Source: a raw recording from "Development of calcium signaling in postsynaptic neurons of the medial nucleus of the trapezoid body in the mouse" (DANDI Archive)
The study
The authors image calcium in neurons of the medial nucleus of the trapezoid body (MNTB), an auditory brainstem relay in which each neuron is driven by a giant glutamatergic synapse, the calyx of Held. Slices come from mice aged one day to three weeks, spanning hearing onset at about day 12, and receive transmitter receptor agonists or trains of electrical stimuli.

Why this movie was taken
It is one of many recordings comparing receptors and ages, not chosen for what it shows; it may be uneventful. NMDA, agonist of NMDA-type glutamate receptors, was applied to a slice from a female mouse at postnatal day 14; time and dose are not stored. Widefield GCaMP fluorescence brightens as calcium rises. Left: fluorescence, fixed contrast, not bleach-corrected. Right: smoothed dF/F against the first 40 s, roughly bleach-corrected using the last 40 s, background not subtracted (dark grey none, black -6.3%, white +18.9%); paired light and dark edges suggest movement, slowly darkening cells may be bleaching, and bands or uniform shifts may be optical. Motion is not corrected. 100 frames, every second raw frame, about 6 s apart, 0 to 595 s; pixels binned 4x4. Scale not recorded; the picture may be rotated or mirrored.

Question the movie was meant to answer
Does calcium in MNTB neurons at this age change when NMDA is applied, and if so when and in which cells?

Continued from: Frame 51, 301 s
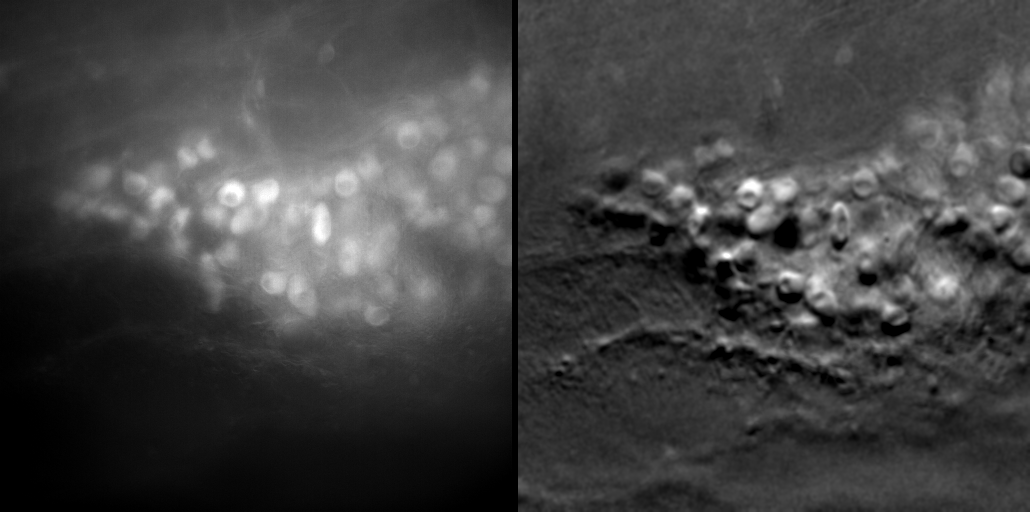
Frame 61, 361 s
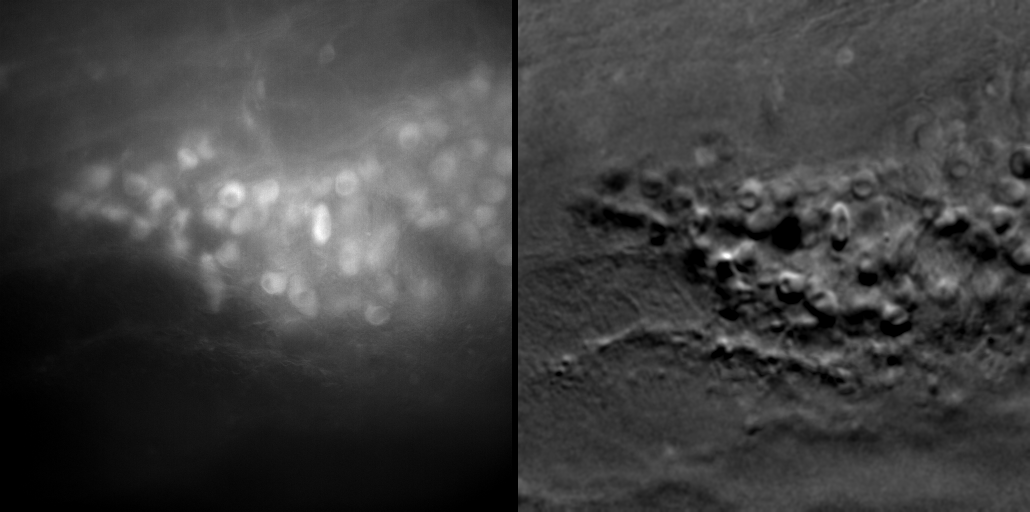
Calcium is falling across most of the responding MNTB neurons, and this recovery is more shared than the staggered rise. The steeply rising neuron at the middle of the upper margin stays bright to about 319 s, then its cytoplasmic rim dims to only slightly above baseline by 361 s. Its adjacent soma fades sooner, mostly by 331 s. The soma low in the wide end loses about two thirds of its rise, and the upper wide-end group with its surrounding glow and the tapered-end cells also decline.

These falls continue after the tissue above the cluster brightens again by 349 s, and the drift edges persist, so neither optical dimming nor the slice moving back explains them. Their reversibility strengthens the case that the earlier rises were calcium.

NMDA is probably washing out, or its receptors desensitizing, so that membrane extrusion and mitochondrial uptake now outpace entry; repolarization would restore magnesium block and close voltage-gated channels. The darkened central soma does not recover. It has almost no brightness of its own left above its surroundings, which favours lost GCaMP, or displacement of that cell, over a calcium change.

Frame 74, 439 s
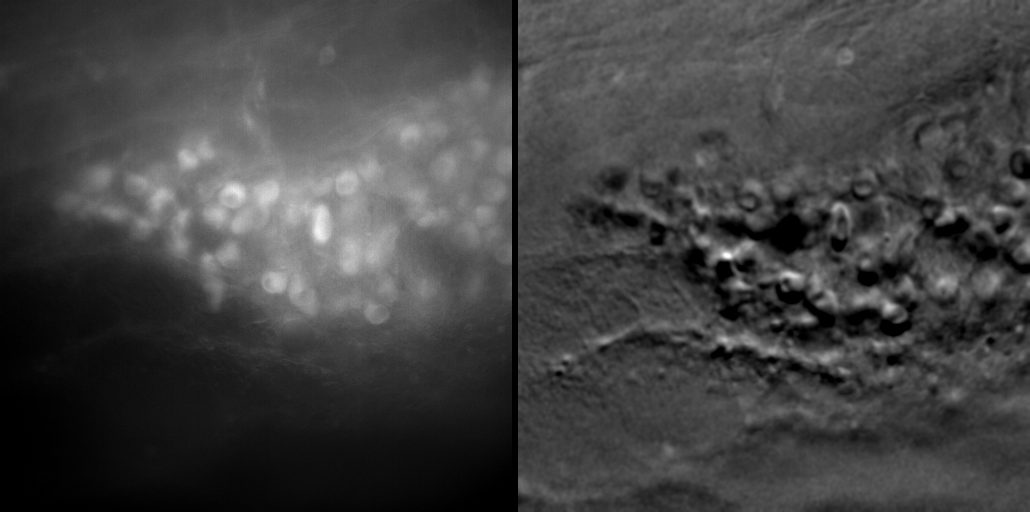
Calcium is settling back toward baseline in the MNTB neurons, slowly now that most of the recovery is over, and no new soma clearly joins the response. The neuron that rose steeply at the middle of the upper margin shows only a thin, faintly light rim, and the upper wide-end group dims a little further by about 397 s, then changes little. This slow tail fits extrusion and mitochondrial release of stored calcium after NMDA receptor entry has waned, though bleaching or focus could contribute.

Two somata low in the wide end stay light to 439 s. One of them responded strongly and had lost about two thirds of its rise by 361 s, but has not fallen further; the other only ever rose by a few percent. They may be clearing calcium slowly, but a lasting focus or position change would look similar.

The dark area around the lost central soma deepens and widens toward the tapered end, and a rounded area beside the bright elongated cell also darkens. The soma's contrast with its surroundings no longer changes, so this is mostly the neighbours' calcium glow fading, with small lasting displacements, rather than calcium falling below rest.

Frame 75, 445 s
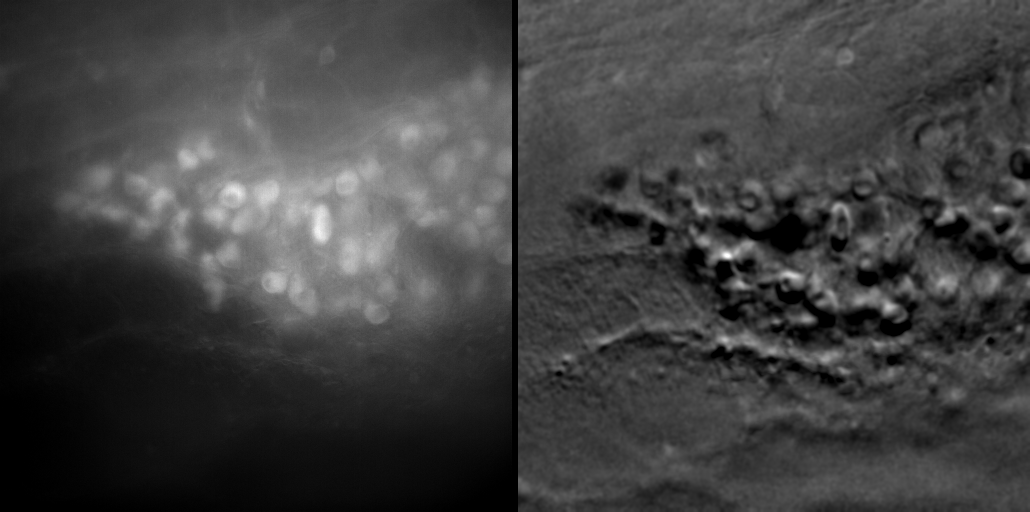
The MNTB neurons show no visible calcium change over these 6 s: no soma brightens or dims on its own, and the GCaMP rims keep the same pattern. The neuron that responded steeply at the middle of the upper margin keeps only its thin light rim, and the two somata low in the wide end stay light. The slight loss of brightness is the same across neurons and cell-free tissue, so it is probably optical.

This stillness fits neurons in which calcium entry and removal are nearly balanced again, probably with NMDA receptors closed, desensitized or blocked by magnesium. It does not show that the low wide-end somata are still admitting calcium; a fixed focus change would also hold this steady. The lost central soma and the drift edges are unchanged, in keeping with lasting loss or displacement rather than calcium falling below rest.

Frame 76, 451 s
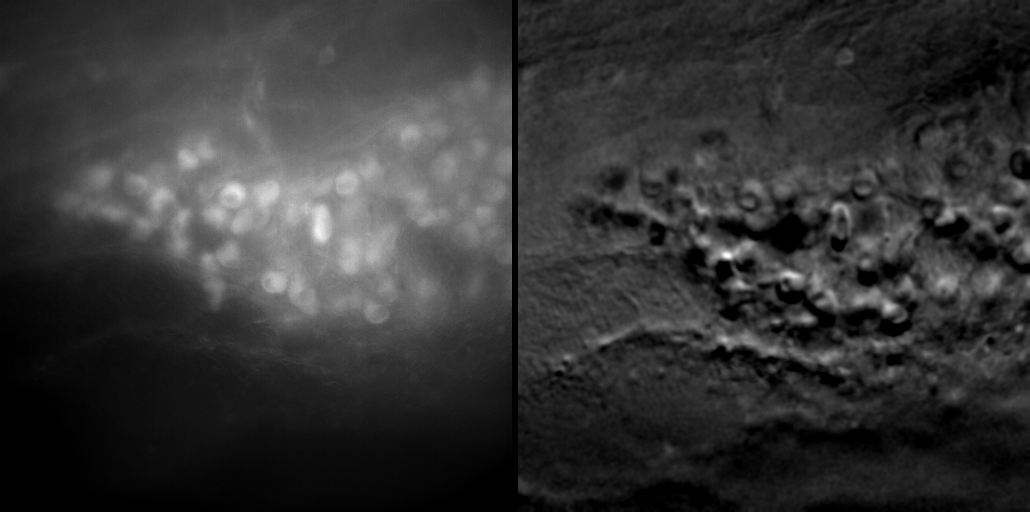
The MNTB neurons again show no calcium change of their own over these 6 s. The dF/F falls by 4 to 5% in straight bands toward the top and bottom of the field, dimming whatever tissue lies there, but hardly changes through the middle of the cluster. A change in the lamp or camera would do this; calcium leaving neurons should instead darken individual somata.

The two somata low in the wide end keep their brightness, and the neuron that rose steeply at the middle of the upper margin keeps its faint rim. Calcium entry and removal therefore probably remain near balance, with no sign of a second NMDA response. The lost central soma stays dark and the drift edges keep their shapes, so the tissue has not visibly moved back.

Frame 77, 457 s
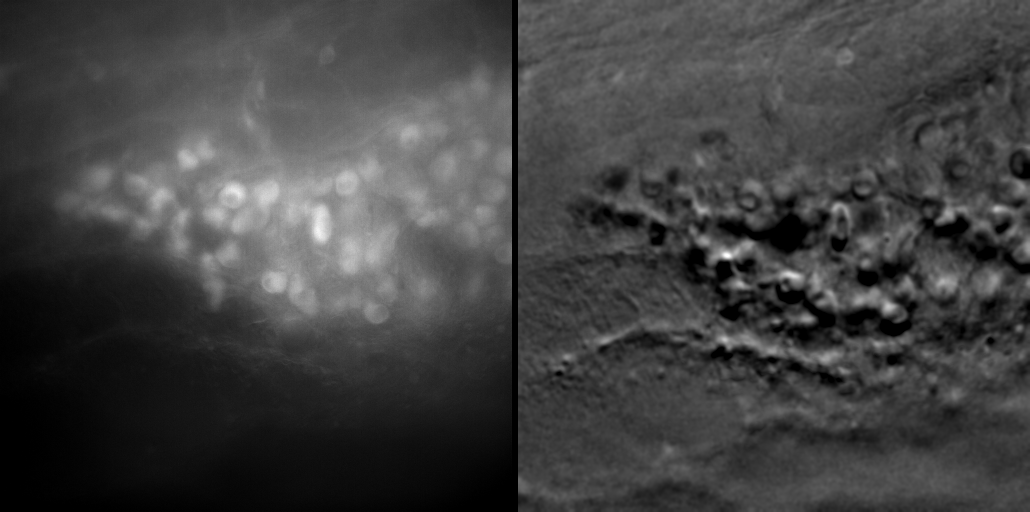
The MNTB neurons show no calcium change of their own over these 6 s. The brightness lost at 451 s returns in the same bands above and below the cluster, by about 5% at their strongest, while the somata through the middle of the cluster barely change. Such a quick reversal along straight bands supports an optical cause, because calcium entry should lift individual neurons above their surroundings.

The two somata low in the wide end remain light relative to their neighbours, and the neuron that rose steeply at the middle of the upper margin keeps only its faint rim. Entry and removal of calcium are therefore probably still near balance, with no sign of a renewed NMDA response. The lost central soma and the drift edges keep their shapes through the flicker, so whatever removed that cell's signal and displaced the tissue has neither reversed nor visibly progressed.

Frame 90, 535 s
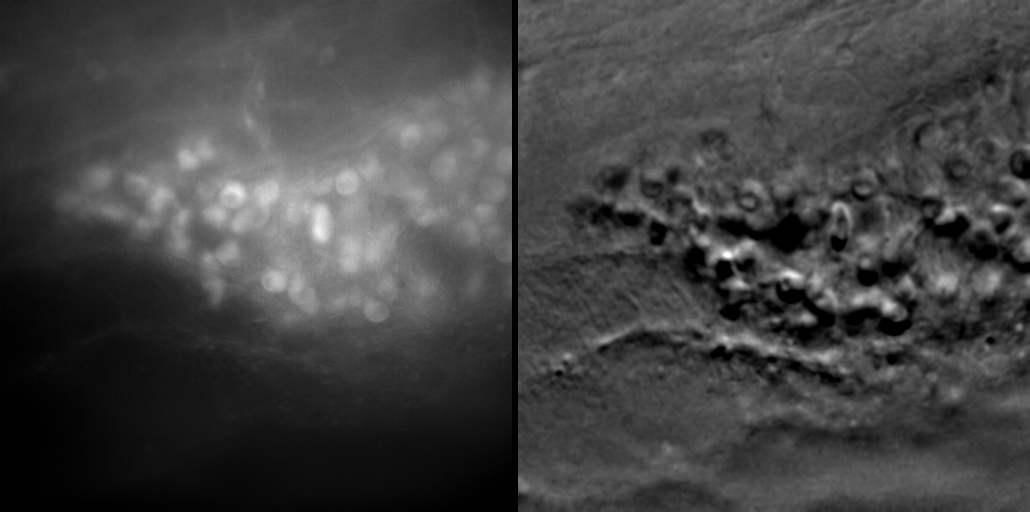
The MNTB principal neurons stay near calcium balance for these 78 s, while a small cell well above the cluster loses signal. It is the small cell with thin processes that lit up at 168 s. Measured against its surroundings it never switched off: its signal declined slowly after 174 s and was still slightly raised at 457 s. Between about 480 and 510 s its interior fades to a faint outline, in raw fluorescence too. Calcium extrusion and uptake outpacing entry could finish its recovery this way, but the elongated body nearby dims at about the same time, and the fibre strands below the cluster and fine structure above it have softened slightly, so a small focus change probably explains at least part of the fade. Its long, thin processes suggest a neuron, though an astrocyte cannot be excluded.

Within the cluster, the two low wide-end somata remain light and no neuron clearly brightens, so there is no sign of a renewed NMDA response. The lost central soma and the drift edges also persist, indicating lasting loss or displacement.

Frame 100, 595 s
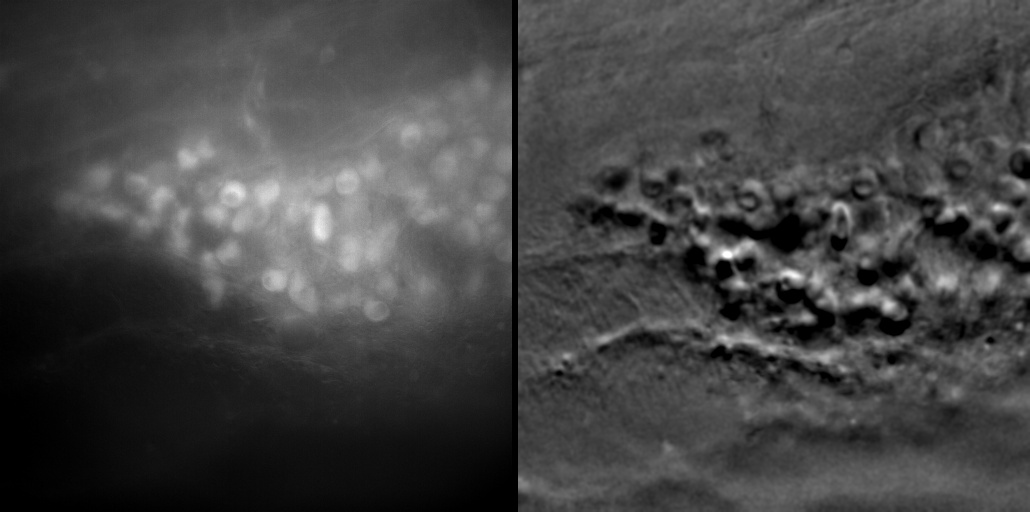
The MNTB neurons end the recording quiet: no soma brightens or dims on its own over this last minute, and the small cell above the cluster stays faded. Calcium entry and removal are probably balanced, with no renewed NMDA response. Full recovery cannot be claimed, however, because the bleach correction uses these final 40 s and could hide a small calcium offset shared by all the cells.

The two low wide-end somata remain light and diffuse. The brighter of them did respond and recover by about two thirds, so its remaining few percent is an offset left after a real calcium rise; slow clearance, displacement or defocus could each maintain it. The central soma that darkened from 240 s never regained its brightness, and the drift edges persist, so the tissue never returned to its starting state.

Overall, the movie supports a staggered calcium rise that began above the cluster at about 162 s, reached the tapered end by 168 to 180 s, and spread through most neurons of the middle and wide end between about 186 and 276 s, followed by recovery. Attributing it to NMDA remains an inference without the application time.

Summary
MNTB principal neurons normally receive glutamate from one calyx of Held each. Bath NMDA can bypass it, opening NMDA receptors directly; depolarization then eases magnesium block and can recruit voltage-gated calcium channels. The neurons stayed near baseline through 156 s while the slice drifted. From 162 to 168 s a small cell, an elongated cell body and the neuropil above the cluster brightened along a slanted front. Somata at the tapered end followed from 168 to 180 s and the upper wide end from 180 to 192 s. Calcium then climbed through most of the middle and wide end, peaking between about 246 and 288 s at roughly 5 to 16% above the level at 156 s, steepest in one neuron at the middle of the upper margin. Most neurons lost half of their rise between about 290 and 350 s, with a tail to about 440 s, probably as extrusion and mitochondrial uptake outpaced waning entry. One central soma instead lost most of its fluorescence between 234 and 276 s and never regained it. The neurons then stayed quiet to 595 s, though the tissue remained displaced.

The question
Yes, with one limit. Calcium probably rose in most principal neurons of this P14 slice, beginning at 168 to 180 s at the tapered end and spreading through the cluster by about 276 s, then recovered. When the drift is followed, 29 of 32 measured cluster somata gain more than 3%; a few at the lower tapered margin do not. The weakest rises could be scattered light from neighbours, because this is widefield imaging. The best evidence is the steep upper-margin neuron and the upper wide-end group, which brightened in place and then recovered while the displacement persisted. The limit is cause. The application time, dose and a blocker are missing, so NMDA is inferred. The inference is helped by three other P14 slices and one P8 slice of this study, given NMDA or AMPA, which begin to brighten at almost the same clock time (about 156 to 168 s), as if agonist were given on a fixed schedule; a P21 slice given NMDA shows no such rise.

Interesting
Responses spread over more than a minute, from the tissue above to the tapered end, the wide end and the middle. A drug front entering from one side would explain the order; receptor number or potassium conductance could add to it. I am fairly confident of the order, less of the cause. Local NMDA puffs, with and without D-APV, TTX or potassium-channel blockers, would test it.

Two somata at the base of the tapered end gained little until 258 s, then jumped to 10% or more within about 20 s. This would fit magnesium block giving way once a cell depolarizes far enough. Confidence is moderate; lowering magnesium should make such cells respond earlier and more smoothly.

One central soma rose modestly with its neighbours and then lost about four fifths of its brightness above the surroundings within some 40 s, permanently, while cells beside it stayed bright. NMDA makes cultured cortical neurons swell (PMC3758302), so membrane failure with leakage of GCaMP, or dilution by swelling, is possible. The slice also lurched slightly at 240 s, so the cell may have left the plane. Confidence is low. A structural label, z-stacks and a dye that enters only damaged cells would separate these.

